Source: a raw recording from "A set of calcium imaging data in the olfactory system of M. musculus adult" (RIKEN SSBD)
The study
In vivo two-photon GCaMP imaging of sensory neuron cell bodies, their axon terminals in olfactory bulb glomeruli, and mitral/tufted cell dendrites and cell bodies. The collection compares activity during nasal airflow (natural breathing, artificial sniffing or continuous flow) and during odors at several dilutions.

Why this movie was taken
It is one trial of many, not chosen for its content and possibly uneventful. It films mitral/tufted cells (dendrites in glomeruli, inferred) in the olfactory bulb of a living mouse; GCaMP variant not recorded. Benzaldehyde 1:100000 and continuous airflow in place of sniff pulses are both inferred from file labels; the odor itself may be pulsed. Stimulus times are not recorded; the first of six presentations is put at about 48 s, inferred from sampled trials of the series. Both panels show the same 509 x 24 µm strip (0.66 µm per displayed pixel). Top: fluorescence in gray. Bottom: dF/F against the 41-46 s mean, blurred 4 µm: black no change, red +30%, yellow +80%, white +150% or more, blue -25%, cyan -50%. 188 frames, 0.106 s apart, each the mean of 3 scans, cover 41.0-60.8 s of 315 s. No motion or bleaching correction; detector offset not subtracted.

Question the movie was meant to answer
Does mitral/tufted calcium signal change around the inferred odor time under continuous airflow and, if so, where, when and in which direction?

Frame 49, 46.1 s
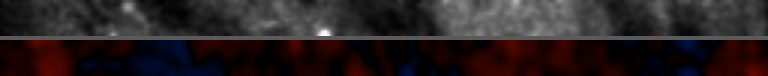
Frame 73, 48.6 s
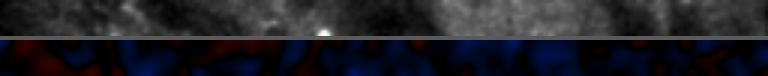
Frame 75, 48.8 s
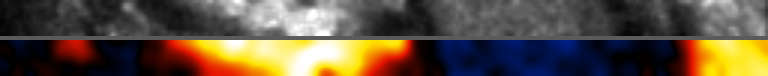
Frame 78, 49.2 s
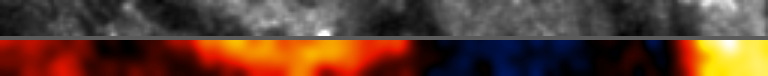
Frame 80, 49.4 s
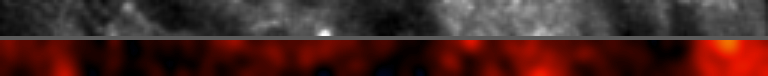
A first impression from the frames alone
A cycle of about 0.8 s runs before, during and after the response although airflow is inferred to be continuous. Frames: the original glomerulus peaks at 43.7, 44.5 and 45.2 s. The strong bursts start about 0.7 and then 0.9 s apart. The far-end spot flashes at about 53.9, 54.7, 55.4, 56.3, 57.0 and 57.8 s. Pulsed odor alone would not explain the cycles before and after. Inference: residual breathing-linked flow, a central respiratory signal or intrinsic bursting of external tufted cells could carry it. The rhythm moves between places, so it may be a common hidden clock that each site shows only when near threshold. The intervals vary, and after the bursts the spot does not follow an exact extrapolation of the burst phase, so a single clock is not established.

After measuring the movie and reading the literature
Brief local rhythms, not one shared clock
In this single mouse smell-centre recording, one glomerulus pulsed a few times about every 0.8 seconds before the odor response, and one small spot perhaps did so after it, but nothing shows that they shared a beat with each other or with the odor bursts.

What could not be tested comes first: there is no breathing or flow trace, no sister movie, and only 19.8 of 315 s. The cause of any rhythm here is therefore untested. The probable source paper was not open to me.

The first reader saw one cycle of about 0.8 s before, during and after an odor response in mouse olfactory bulb and suggested a hidden clock. One of the three pieces is solid, one suggestive, one does not fit, and the clock is not supported.

Before the response, one large glomerulus carries a 1.22 Hz component (p 0.0007). In a blind grid, 7 of 32 tiles show it, all in that glomerulus, one surviving correction. It is brief: three evenly spaced peaks from 43.7 to 45.2 s, then gaps of 1.0, 1.1 and 0.6 s.

After the response, a small spot flashes six times between 53.9 and 57.8 s, 0.78 s apart with 8% variation, a run rare in simulated noise (0.02-0.2%). But the reader chose it by eye, 0 of 32 tiles pass correction, and removing estimated motion leaves p 0.052.

The odor bursts differ. Two territories fire together at 48.9 and 49.6 s with a weak third event at 50.6 s, so the gaps are about 0.7 and then 1.0 s. The original glomerulus is suppressed at the first burst and peaks at 49.45 and 50.03 s, alternating with them. One clock driving all sites in phase would not do this.

The glomerulus and the spot do not covary in either window. Territory A lacks the rhythm where a 1.6% one would always have been found. Elsewhere the negatives are weak: power is 45-75%, and the glomerulus keeps the same 1.22 Hz amplitude afterwards, buried in noise. The shared frequency, and three early peaks that fit the late phase, also keep weak respiratory drive alive.

Could processing have made it? Averaging three scans to 9.4 frames per second could fold a heartbeat near 8.2 Hz to 1.2 Hz; raw scans are unavailable. Confinement to one glomerulus and no matching motion speak against it. dF/F scaling cannot create a rhythm, but the short excerpt can make a chance run look regular.

Breathing-locked mitral/tufted activity is known, and external tufted cells burst alone at about 2.6 Hz in slices. The nearest paper, PMC3027679, found no slow LFP rhythm under steady nasal flow in rats. What would be new is a few cycles in one glomerulus of one movie. I favour a brief local episode at about 50%, weak respiratory drive at 30%, chance at 15%.

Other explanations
1. Weak respiratory drive (residual nasal flow, pressure or central), seen by near-threshold sites. About 30%. For: matching frequency; residual 1.22 Hz amplitude in the original glomerulus afterwards; incomplete power elsewhere; anesthetized mice in one study breathed at 0.79 ± 0.81 Hz. Against: no demonstrated common phase, none in A at 1.6%, early rhythm not sustained; in rats continuous nasal flow gave no slow respiration-locked LFP rhythm.

2. Chance run picked out by eye. About 15% for both episodes, considerably likelier for the spot alone. For: after the odor 3 of 32 tiles are significant and 0 pass correction; spot p becomes 0.052 after motion regression; sub-windows fail. Against: original glomerulus p 0.0007 and 7 contiguous tiles; six-peak run rare in surrogates.

3. Motion or aliased heartbeat. About 5%. Frames at 9.4 Hz would fold a heart rate near 8.2 Hz to 1.2 Hz; the three-scan mean damps but does not remove it (inference; raw 28 Hz scans unavailable). Against: no matching motion, neighbouring regions lack it; the 0.40 spot correlation vanishes when the spot is left out of the motion estimate.

4. Odor-delivery rhythm. Under 5% for the before and after episodes; it could shape the burst train, but no stimulus record exists.

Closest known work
Nearest: PMC3027679 (opened), rat double cannulation. Continuous deodorized nasal flow at 200, 500 and 800 ml/min never gave a slow rhythm in the LFP. Same: steady nasal flow. Differs: rat LFP averaged on the respiratory cycle, so a local non-respiratory rhythm would be missed. Left as new: only a few regular cycles in one mouse glomerulus under inferred steady flow, unreplicated.
PMC5776129 (opened): external tufted cells burst spontaneously at about 2.6 Hz in mouse slices. Same: rhythmic local bursting without breathing. Differs: slice, electrophysiology, faster.
PMC3432043 (opened): respiration-linked slow oscillations in freely breathing rats; cites loss without nasal airflow and intrinsic shaping. Differs: natural breathing, intracellular.
PMC3610170 (opened): mouse mitral/tufted GCaMP2; anesthetized breathing 0.79 ± 0.81 Hz, sniff-locked fluorescence. Differs: natural breathing.
PMC3778317 (opened): 34 of 66 stimulation-responsive units burst with respiration at 1-4 Hz. Differs: natural breathing, spikes.
PMC7378796 (opened): sniff-locked GCaMP6f signals; cites Iwata 2017. Differs: natural breathing.
PMC13330860 (opened): human bulb theta (2-8 Hz) aligned by single sniffs. Differs: species, band, sniff-triggered.

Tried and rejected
A single clock in phase: bursts and later early peaks miss it. Lagged correlations: no pair of eight tests exceeds surrogate range (lowest p 0.068, original glomerulus with A before). My own first power claim used amplitudes above the fitted 1.6% and 2.2%; at fitted amplitudes power fell to 50% (original after) and 75% (spot before), and B is weakly tested. Motion for the spot: the 0.40 correlation came from the spot inside the motion box, yet motion regression still weakens the spot to p 0.052. Bright fixed spot: no 1.22 Hz peak. Dark gap after the odor gave 1.32 Hz, narrow-band p 0.039, whole-band p 0.17, and one tile near columns 208-223 gave 1.22 Hz, p 0.057; these two weak hits would favour a wider drive. First map script crashed, rerun. Ten searches found no paper describing this under continuous flow; the probable source was not open.

